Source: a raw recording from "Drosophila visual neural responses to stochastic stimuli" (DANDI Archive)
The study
The authors image neurons of the motion-detection circuit in the optic lobe of living fruit flies during visual stimulation. They alter ion channel expression in single cell types to ask how input timing relates to the speed tuning of motion detection. CT1 is an inhibitory amacrine cell that provides input to the direction-selective T4 cells.

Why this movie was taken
It is one of many recordings of CT1 activity, from control flies and flies with RNAi against the calcium channel cacophony in CT1. This is a control female (CT1_GC6f), no manipulation listed. One panel shows two-photon fluorescence (930 nm) of GCaMP6f in CT1, brighter when calcium rises. Whether medulla or lobula was imaged is not stated. The clip is a mid-session excerpt (raw frames 5069-5848 of 11577), 0-59.69 s, 195 frames, each averaging 4 raw frames (about 0.31 s at the stated 13 Hz; a 3 Hz header is taken to be an error). Fast changes are blurred. The stimulus and its timing are not stored. Scale unknown; orientation may be rotated or mirrored; contrast fixed; 1 px smoothing; enlarged 2x. Frames appear motion-corrected, so black margins or jumps may occur; bleaching is uncorrected. Horizontal stripes or uniform flicker are probably stray stimulus light. The clip was not chosen for its content and may be uneventful.

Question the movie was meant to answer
How does the calcium signal in CT1 of a control fly vary over time and between places during a visual-stimulus session, if at all?

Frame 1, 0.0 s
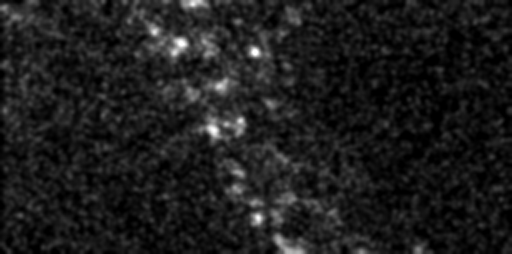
CT1 is a single wide-field amacrine cell in each optic lobe. Other work shows that it sends a small terminal into nearly every retinotopic column of medulla layer 10 and lobula layer 1. Thin neurites join these terminals and isolate them electrically, so each can follow its own patch of visual space almost as a separate unit. In the medulla, columnar ON cells such as Mi1 excite the terminals, which release GABA onto T4 dendrites, and this inhibition helps make T4 direction selective. Calcium entry, probably in part through the voltage-gated channel cacophony, links terminal depolarisation to transmitter release. This control recording shows how GCaMP6f signals behave when that channel is intact.

Here CT1 appears as a slanting band of separate bright puncta and small clusters, with little signal on either side, as expected for a layer of columnar terminals cut by the imaging plane. Whether this is medulla or lobula cannot be told. A few puncta are much brighter than their neighbours, so calcium may already differ between terminals. One frame, however, cannot separate activity from differences in terminal volume, sensor level or focus, and photon noise is high. Only changes at the same punctum over time will show which terminals are responding.

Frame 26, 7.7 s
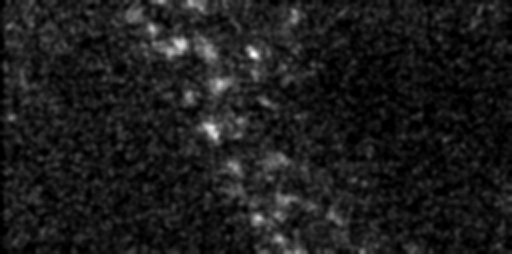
CT1's terminals held a fairly steady calcium signal for about six seconds and then dimmed over much of the band. After a small early bump around 0.9 s the summed signal stayed level until 5.8 s, but from 6.5 to 7.7 s it is about 13% lower. The loss is strongest toward the lower band, where the lower-band terminal falls by roughly a third and the small cluster beside mid-band fades, while the brighter upper terminal and the compact punctum at the band's edge nearly hold. The same puncta stay brightest throughout, so most of the contrast between terminals is lasting and probably reflects volume, sensor level, depth or tonic calcium.

A fall shared by neighbouring terminals suggests less drive to several columns rather than an event in one. Such a fall can itself be a visual response: in lobula layer 1, CT1 terminals lose calcium when light increases at the centre of their receptive field (PMC8371135). A focus shift that affects the lower band more than the upper could also do it.

The earlier steadiness does not mean the terminals were silent: brief transients, or small responses to a rapidly varying stimulus, would be blurred by averaging or buried in photon noise.

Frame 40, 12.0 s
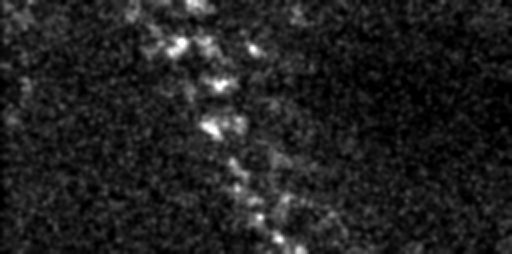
CT1's terminals are raising calcium together. The band reaches a low at 8.0 s, stays dim with only small recovery until 11.4 s, and then jumps at 11.7 s and stays up at 12.0 s, about a quarter above that dim level. The mid-band terminal, the small cluster beside it, the terminal just above, both members of the upper pair and several terminals further down all take part, while the tissue beside the band does not brighten, so a uniform gain in light does not fit. The compact punctum at the band's edge brightens only for one frame.

A rise in many columns at once is notable in a cell whose terminals are electrically isolated from one another. It suggests that their columnar inputs were driven together, as a stimulus covering many columns would do, although a slow signal reaching the whole CT1 cell is also possible. A focus shift could add to it, since some outlines change.

Before the jump the terminals only fluctuated; the alternation of the terminal above mid-band between 9.2 and 10.5 s is no larger than frame-to-frame noise.

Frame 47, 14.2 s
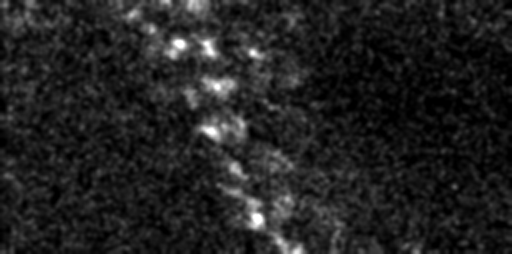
CT1's terminals keep the shared calcium rise and build on it. After a brief dip at 12.3 s the band climbs again from 12.6 s, and at 14.2 s it is more than a third brighter than before the jump at 11.7 s. The terminal above mid-band and both members of the upper pair stay clearly raised, mid-band and its small cluster are bright, and the lower-band terminal and the thin process above it strengthen most at the end, the lower-band terminal to about twice its level before the rise. The edge punctum gains little.

An elevation that lasts over two seconds is longer than the decay expected of GCaMP6f after one brief calcium entry, so the terminals were probably driven repeatedly or continuously. The layout and outlines of the puncta remain much as they were when the band was dim, which favours calcium over a change in the sampled plane, although axial motion cannot be excluded without a calcium-insensitive marker. The lower terminals still vary from frame to frame, so the timing of each terminal's peak is uncertain.

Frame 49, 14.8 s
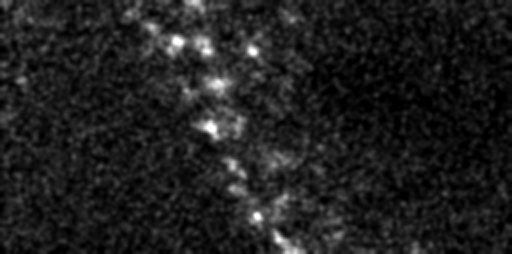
CT1's terminals are still in their raised state but begin to lose signal over these 0.6 s. The band drops by about 7% from 14.2 to 14.8 s yet remains about a quarter brighter than before the rise at 11.7 s. The mid-band terminal, the terminal above it and the upper pair stay bright.

The lower-band terminal falls fastest, from its peak at 14.2 s back close to its earlier range by 14.8 s. GCaMP6f can decay this fast after calcium entry ends, but this terminal also swings widely between single frames. The compact punctum at the band's edge goes the other way and becomes rounder and stronger, so a uniform change in light does not explain the decline. Separate timing of drive to different columns could produce such differences, and residual tissue motion and photon noise add to them.

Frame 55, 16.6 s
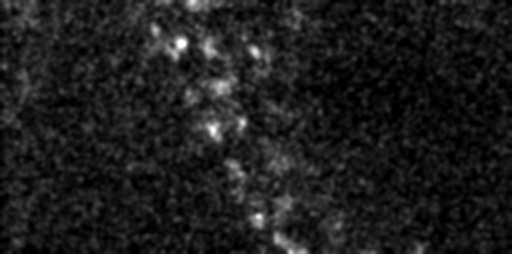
CT1's terminals lose the shared calcium signal over these 1.8 s. The band falls by about a tenth between 14.8 and 15.1 s, pauses, and by 16.6 s is about 17% lower. The dimmer member of the upper pair loses the most, the terminal above mid-band drops at 15.1 s and does not regain its former level, and mid-band dips at 15.1 s with only a brief partial recovery at 15.7 s. The lower-band terminal, weak at 15.1 s, comes back part of the way. A decline over one to two seconds fits waning excitatory drive to several columns, with calcium cleared from each terminal.

The edge punctum keeps its own course: it is compact and bright through 15.7 s, then dimmer and more elongated by 16.6 s. A calcium fall in one electrically isolated terminal should lower its brightness without necessarily changing its shape, so slight tissue motion or a focus shift probably contributes there. The small cluster beside mid-band also changes outline while staying visible.

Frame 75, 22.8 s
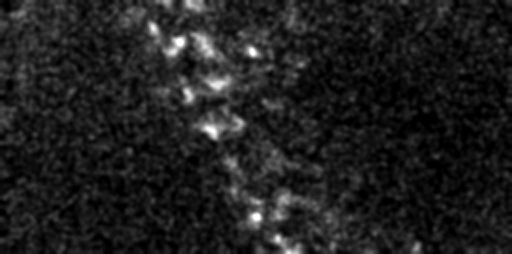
CT1's upper and middle terminals raise calcium again after several seconds at a low level. From 16.9 to 20.9 s the band changes little; from 21.5 s it brightens, by about 12% on average by 22.8 s. The dimmer member of the upper pair gains most, more than a third, followed by the small punctum beside the above-mid-band terminal and that terminal itself, which gain a fifth or more. Mid-band and the lower-band terminal add only a few percent, close to their noise, and the thin process between them does not rise, so this event is weighted toward the upper band, whereas the rise at 11.7-14.2 s reached most of it. That graded pattern argues against uniform light. It fits drive that differs between columns, held local by CT1's thin neurites.

A slow focus drift remains an alternative for part of it. The two brightening upper terminals become better defined, and the small punctum narrows as it sharpens at 22.8 s. The arc-like process near the lower-band terminal, however, brightens with the upper terminals, which fits a signal shared along the cell at least as well as a moving plane.

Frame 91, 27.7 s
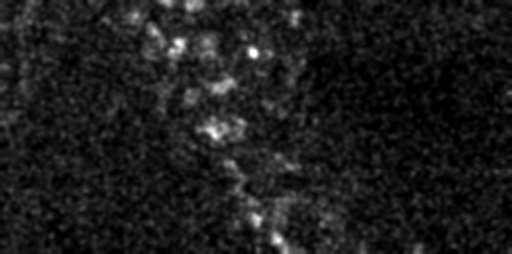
CT1's upper terminals reach the top of their shared rise at about 23.1 s and then lose it together over roughly four seconds. The terminal above mid-band is brightest at 23.1 s, the dimmer member of the upper pair is highest around 22.5-23.4 s, and the brighter member and the arc-like process stay strong to about 24.3 s. The band as a whole then slides down by about a fifth by 27.1-27.7 s. Single frames scatter, with the terminal above mid-band up at 24.3 and 26.2 s and the dimmer upper terminal up at 26.8 s, but both follow the same overall decline. Waning drive to several columns fits this, and a fall lasting seconds is slower than GCaMP6f's own decay would require.

The edge punctum stays compact and bright to the end, which rules out bleaching or a uniform light change as the whole cause. A focus change may still contribute: the fading upper terminal goes from elongated to a diffuse patch, the small punctum beside the above-mid-band terminal blurs as it fades, and a thin neurite-like line is clearest late in the interval.

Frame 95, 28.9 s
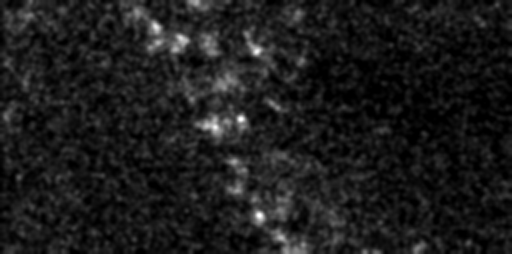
CT1's terminals go on losing signal over these 1.2 s, and the loss is shared along most of the band. From 28.0 to 28.9 s the band is on average about a tenth or more below its level just before 27.7 s, lowest at 28.6 s. The terminal above mid-band fades and stays dim and diffuse, both members of the upper pair weaken, the lower-band terminal dips at 28.6 s, and mid-band also drops at 28.3-28.6 s before coming back at 28.9 s. Less excitatory drive to many columns could lower calcium this way; active inhibition of CT1 cannot be told apart from it.

The edge punctum does not follow the others. It gains a thin tail at 28.3 s, loses it at 28.6 s and regains it at 28.9 s, as if a joining neurite were moving in and out of the plane, and a short neurite-like segment below it is also clearer at 28.9 s. The terminal above mid-band loses its outline as it dims. A slight shift in the sampled plane therefore probably adds to the local detail, though it need not explain a fall seen in so many terminals.

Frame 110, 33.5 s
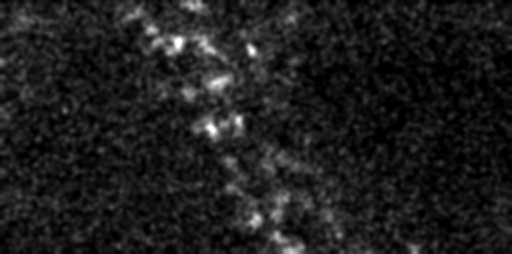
CT1's upper and middle terminals recover together, the third such rise in the clip. The band is at a low from 29.2 to 30.5 s, brightens from 31.4 s and is about 18% higher from 32.0 to 33.5 s. The terminal above mid-band and the brighter member of the upper pair each gain more than 40%, strongest between 32.0 and 33.2 s, and the dimmer upper member and mid-band gain about a quarter. The lower-band terminal and the thin process above it stay flat, and the edge punctum changes little, so neither uniform light nor an equal calcium rise throughout the cell fits.

Renewed excitatory drive to the columns of the upper band, kept local by CT1's thin neurites, could do this. The terminal above mid-band and the dimmer upper terminal also led the rise by 22.8 s, which suggests that those columns received stronger or more effective drive. A focus shift still competes locally: the terminal above mid-band goes from a diffuse patch to a sharp bar, and a thin process extends from the dimmer upper terminal at 33.5 s. Without stimulus timing this cannot be called a repeated visual response.

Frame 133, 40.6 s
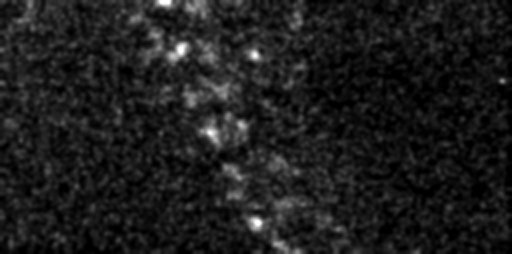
CT1's raised state first spreads down the band and then drains away over about five seconds. At 34.8-35.7 s, after a brief dip at 34.5 s, the lower-band terminal, the thin process above it, mid-band and its small cluster are bright at the same time as the upper terminals. The lower terminals thus join about two to three seconds after the upper ones, as if the drive, or the calcium, arrived later there.

From 36.0 s the band declines, and by 39.4-40.6 s it is about 16% lower. The terminal above mid-band falls furthest, to a faint patch at 40.6 s; the dimmer upper terminal fades too, mid-band and the brighter upper terminal lose less, and the edge punctum shows no lasting loss, so bleaching or a light change cannot be the main cause. The thin process stays bright until about 38.8 s. Waning excitatory drive that ends at different times in different columns would produce this, and the decline is slower than GCaMP6f's own decay would require. At 40.6 s the band has shifted together, probably carrying the new bright punctum at the upper margin into view, so motion clouds the last step.

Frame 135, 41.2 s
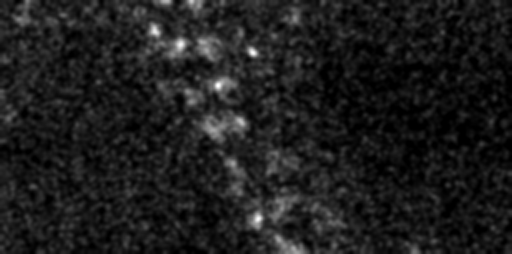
CT1's terminals change in opposite directions over these 0.6 s, with no calcium rise shared along the band. The terminal above mid-band, a faint patch at 40.6 and 40.9 s, has a bright spot at 41.2 s, while the mid-band terminal below it dims and spreads out. The dimmer member of the upper pair also gains some signal, the edge punctum stays visible but a little weaker, and the lower-band terminal dips and partly recovers. Electrically isolated terminals receiving different excitatory drive could diverge like this, and GCaMP6f can rise within one averaged frame.

A change in the sampled plane probably explains more of it. The brightening is a small spot within the terminal rather than a rise across its earlier outline, and a streak beside the upper pair becomes a compact punctum. The band also shifts back toward the upper margin, where the bright punctum is largely lost, supporting the earlier view that motion had carried it in. The band as a whole stays near its low level, so the spot does not undo the shared decline seen by 40.6 s.

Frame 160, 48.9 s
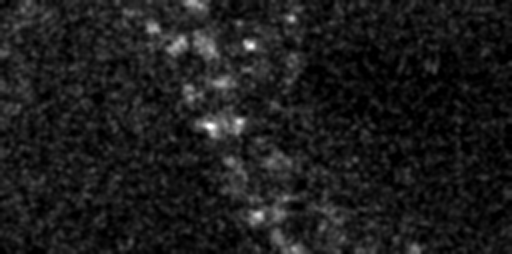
CT1's mid-band terminal and its neighbours go through a modest rise and then fall with the rest of the band. From 41.2 to 43.7 s the band stays low. At 44.9-46.5 s mid-band is more than a quarter brighter, and the small cluster beside it, the small punctum beside the above-mid-band terminal and the lower-band terminal rise with it, while the brighter upper terminal does not. Stronger drive to the columns of the middle and lower band could do this, the reverse of the upper-band weighting seen in the rises by 22.8 and 33.5 s.

Mid-band does not keep the gain: it is back near its earlier level from 46.8 s, although its core remains a bright spot. By 48.3-48.9 s the whole band is dim, about 17% below its level at 44.9-46.5 s. The terminal above mid-band is reduced to a faint bar and both upper terminals weaken, while the edge punctum, after a brief dip at 43.7 s, changes less. A shared loss of drive fits better than bleaching or uniform light. Mid-band's form changes too, ring-like with two brighter ends at 42.5 s, so a shift in the sampled plane probably contributes to local detail.

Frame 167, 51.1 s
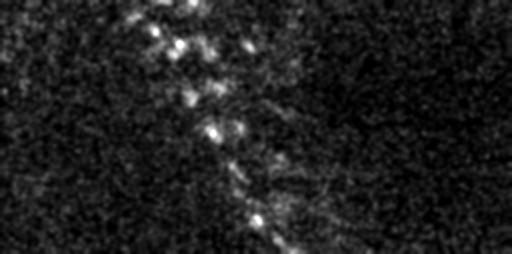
CT1's terminals raise calcium together again, gaining more than a quarter along the band in about two seconds. The lower-band terminal becomes compact and bright from 49.8 s and stays so. The brighter member of the upper pair, the punctum beyond it and the small punctum beside the above-mid-band terminal are much stronger by 50.8-51.1 s. The terminal above mid-band recovers by 49.8-50.5 s, then weakens slightly. Excitatory drive reaching several columns could raise their calcium at slightly different times.

The rise is not equal everywhere. Mid-band's brightest part mostly holds while its smaller side weakens, and the edge punctum ends dimmer, which argues against a uniform light change. The thin process between mid-band and the lower-band terminal becomes sharper, and a separate neurite-like line appears at 51.1 s. That sharpening suggests a change in the sampled plane may contribute, but gains at both ends of the band within the same two seconds are more simply explained by drive shared between columns. Without stimulus timing, the source of that drive is unknown.

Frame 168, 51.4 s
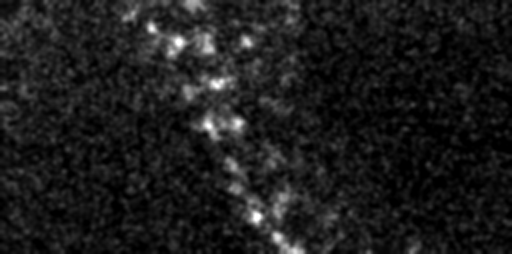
CT1's band as a whole holds its raised level over this 0.3 s step, about a quarter above 48.9 s, while individual terminals change in opposite directions. The terminal above mid-band and the smaller cluster beside mid-band brighten, while the small punctum next to the above-mid-band terminal dims and the bright part of mid-band narrows. The brighter member of the upper pair and the punctum beyond it weaken slightly. The lower-band terminal stays bright. Neighbouring columns with different excitatory drive could do this, because CT1's thin neurites isolate the terminals, and GCaMP6f can rise this fast.

For these local exchanges, movement of the sampled plane and photon noise fit at least as well. The neurite-like line breaks into faint patches, the thin process below mid-band becomes blurred and beaded, and much of the band shifts slightly together. The loss of these fine processes just after they sharpened suggests that focus affected the fine detail, but the shared signal did not go with it.

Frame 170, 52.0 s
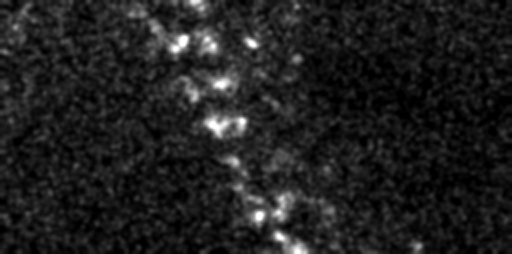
Most CT1 terminals gain signal together between 51.7 and 52.0 s, the sharpest shared rise so far: the band brightens by nearly a quarter in one step. Part of this follows a dip, since at 51.7 s mid-band thins to two dim ends joined by a bridge and terminals at the lower end weaken, but at 52.0 s the band is also about 15% above its level at 51.4 s. Mid-band, both members of the upper pair, the terminal above mid-band, the arc-like process near the lower-band terminal and the lower end all take part, and the edge punctum brightens as well. GCaMP6f could report such a rapid calcium rise if the inputs to many columns were driven together, for instance by a change in a stimulus covering them.

The tissue beside the band hardly brightens, so stray or uniform light does not explain the step. Some outlines change: mid-band becomes V-shaped, its small neighbour hooks, and the punctum beyond the upper pair fades to a diffuse streak. The sampled plane may therefore have moved slightly, but a plane change alone would not be expected to brighten so many separate terminals at once.

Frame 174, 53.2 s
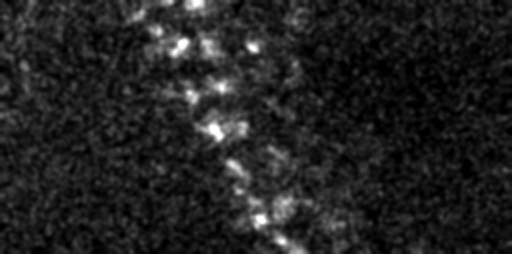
CT1's shared calcium rise grows and lasts, making this the strongest event of the clip so far. The band peaks at 52.3 s, about 60% brighter than at the low around 48.6-49.2 s, and is still about 50% brighter at 53.2 s. Nearly every terminal takes part, from the upper pair to the lower end, together with the arc-like process; the edge punctum gains only weakly.

The terminals do not peak together. The upper pair and the terminal above mid-band are highest at 52.3 s and fall from 52.6 to 53.2 s, while the thin process between mid-band and the lower-band terminal goes on rising to 52.9 s, and mid-band and the lower-band terminal are strong again at 53.2 s. A fast rise followed by a slower, staggered fall is what GCaMP6f would show if a drive common to many columns ended at different times in each. It could come from a stimulus spanning those columns or from a slow signal through the whole CT1 cell. The arc-like process is clearest at 52.3-52.6 s and then breaks up, and the band has shifted slightly by 53.2 s, so a small plane change may add to local differences.

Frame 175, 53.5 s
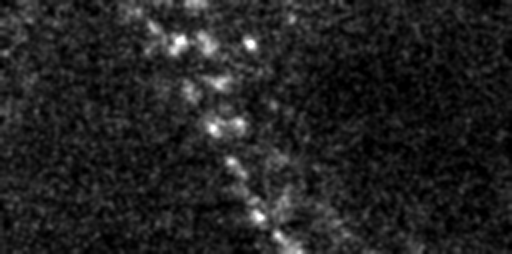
CT1's terminals lose part of the shared signal, about a tenth along the band in one step. The mid-band terminal falls most, and the thin process below it, the lower-band terminal, the small punctum beside the above-mid-band terminal and the arc-like process all dim. The upper pair and the edge punctum hold, so a uniform light change does not fit. Calcium falling as the shared drive wanes could do this, with CT1's thin neurites letting columns decay at different rates; the upper terminals had already begun their fall after 52.3 s.

Mid-band itself argues for some caution. Its smaller side brightens as its larger part shrinks, reversing the change at 53.2 s. The whole band also shifts slightly toward the upper margin, where the marginal terminal is mostly lost, and the patch beside the lower-band terminal thins to a faint streak. Slight tissue motion with a change in the sampled plane may exaggerate this one-frame step, but its direction fits the end of the shared rise.

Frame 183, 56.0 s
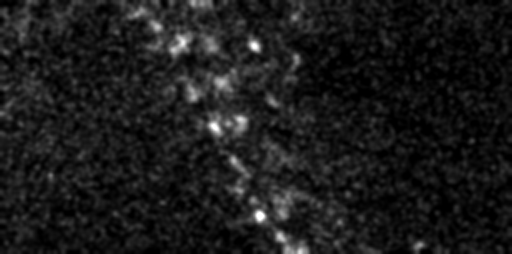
CT1's terminals keep a reduced part of the shared rise for about two seconds and then lose it. From 53.8 to 55.7 s the band hovers near the level it reached at 53.5 s, well below the peak at 52.3 s but still well above the low near 48.9 s, and at 56.0 s it drops by about a tenth in one step. The most consistent change is in the dimmer member of the upper pair: it is still bright at 53.8 s, diffuse by 54.5 s and faint by 56.0 s. Its partner weakens clearly only at the end, while the edge punctum varies without a lasting loss and the lower-band terminal is compact and fairly bright at the end, so neither bleaching nor a light change explains the loss. Drive that wanes at different times in different columns could, because CT1's thin neurites keep calcium local.

The dimmer upper terminal blurs as it fades, so a focus shift may contribute there. The terminal above mid-band and mid-band's smaller side only flicker, both dipping at 55.1 s and recovering by 55.7 s. A neurite-like line beyond them is clear at 53.8-54.5 s, then comes and goes. Two pinpoint spots at 54.5 s, smaller than any terminal and gone by 54.8 s, are probably detector noise.

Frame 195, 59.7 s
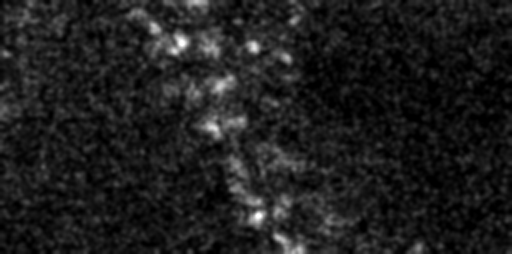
CT1's terminals complete the fall from the shared rise and then return together to a middle level. At 56.3-56.6 s nearly the whole band is dim, about 40% below its peak at 52.3 s: both upper terminals, mid-band, the thin process and the lower-band terminal drop, while the edge punctum stays bright. By 57.2-57.5 s most have recovered, just as the edge punctum weakens, and the band then stays level to 59.7 s. A brief loss of drive to many columns fits this dip of about a second.

Mid-band breaks into three spots at 57.8 s, then two sides that dim by 59.7 s, while the thin process below it broadens and blurs. Such changes of form suggest that the sampled plane still moves a little.

Over the minute CT1's terminals rose and fell together several times, highest at about 14, 23, 35 and 52 s and lowest at about 8, 29, 49 and 57 s, with no net bleaching. The tissue beside the band did not follow, and the puncta kept much the same layout within each swing, so shared calcium change is the likeliest cause. Each terminal also varied in its own way. What drove the swings cannot be known without stimulus timing, and axial motion is not fully excluded without a calcium-insensitive marker.

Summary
CT1 is a wide-field inhibitory amacrine cell. Other work shows a regular arbour in every medulla and lobula column (PMC5435463) and strong compartmentalisation, so local calcium can follow local drive (PMC8371135); its GABA output helps make T4 and T5 direction selective. Here the terminals formed a band of GCaMP6f-bright puncta whose unequal brightness largely persisted from 0 to 59.7 s.

On top of this, the terminals rose and fell together over seconds. The band was highest at about 14.2, 23.1, 35 and 52.3 s and lowest at about 8.0, 28.6, 48.6 and 56.6 s. The last rise was the largest and fastest: about 60% from 48.6-49.2 to 52.3 s, much of it in two steps after 51.7 s. The rises were not identical: those near 23 and 32-33 s were weighted to the upper band, a smaller one at 44.9-46.5 s to the middle and lower band, and the first and last reached nearly all terminals. Tissue beside the band hardly changed, there was no net bleaching, and terminal width did not follow brightness, so shared calcium is the likeliest cause. Slight motion and plane changes added local detail, and the layout drifted somewhat by the last third.

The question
Yes, CT1's signal varies in both time and place, with the cause unresolved. In time, upper and lower parts of the band rise and fall together (correlation 0.78; at most 0.35 when one is shifted in time by more than a second and a half). In place, the brighter upper terminal, mid-band and the lower-band terminal stay bright while others stay dim, which may reflect volume, sensor level or depth as well as calcium; the edge punctum follows the shared swings only weakly. After the shared signal is removed, several terminals still vary over a second or more, which could be column-specific calcium or motion. Another control recording shows abrupt band-wide rises of about 40%, so shared swings are not peculiar to this fly. Without stimulus timing they cannot be called visual responses, and averaging would blur faster ones.

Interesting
1. CT1's terminals are thought to be electrically isolated, yet they swing together, with peaks roughly 9-17 s apart. A stimulus covering many columns, a change in the fly's state or a slow cell-wide signal could do this. The shared swing is fairly secure, its cause is a guess, and so few irregular cycles cannot establish a rhythm. Aligning the signal to the stimulus, with a calcium-insensitive red marker and single-column stimuli, would separate these.

2. CT1's mid-band structure repeatedly shows two bright sides (0, 16.6 and 51.4 s), which share the band's swings only partly. They could be lobes of one terminal or terminals of neighbouring columns. The paired form is fairly secure; independent calcium is a guess, because noise and motion also separate them. Column markers and finer imaging could decide.

3. The edge punctum shifts relative to the upper pair, most clearly around 51.4 s, sometimes bears a neurite-like tail, and follows the shared rises least. It may lie at another depth, belong to a process rather than a terminal, or be a different punctum entering the plane. The displacement is moderately secure, its cause is not. Fast volumetric imaging with a structural marker would test this.

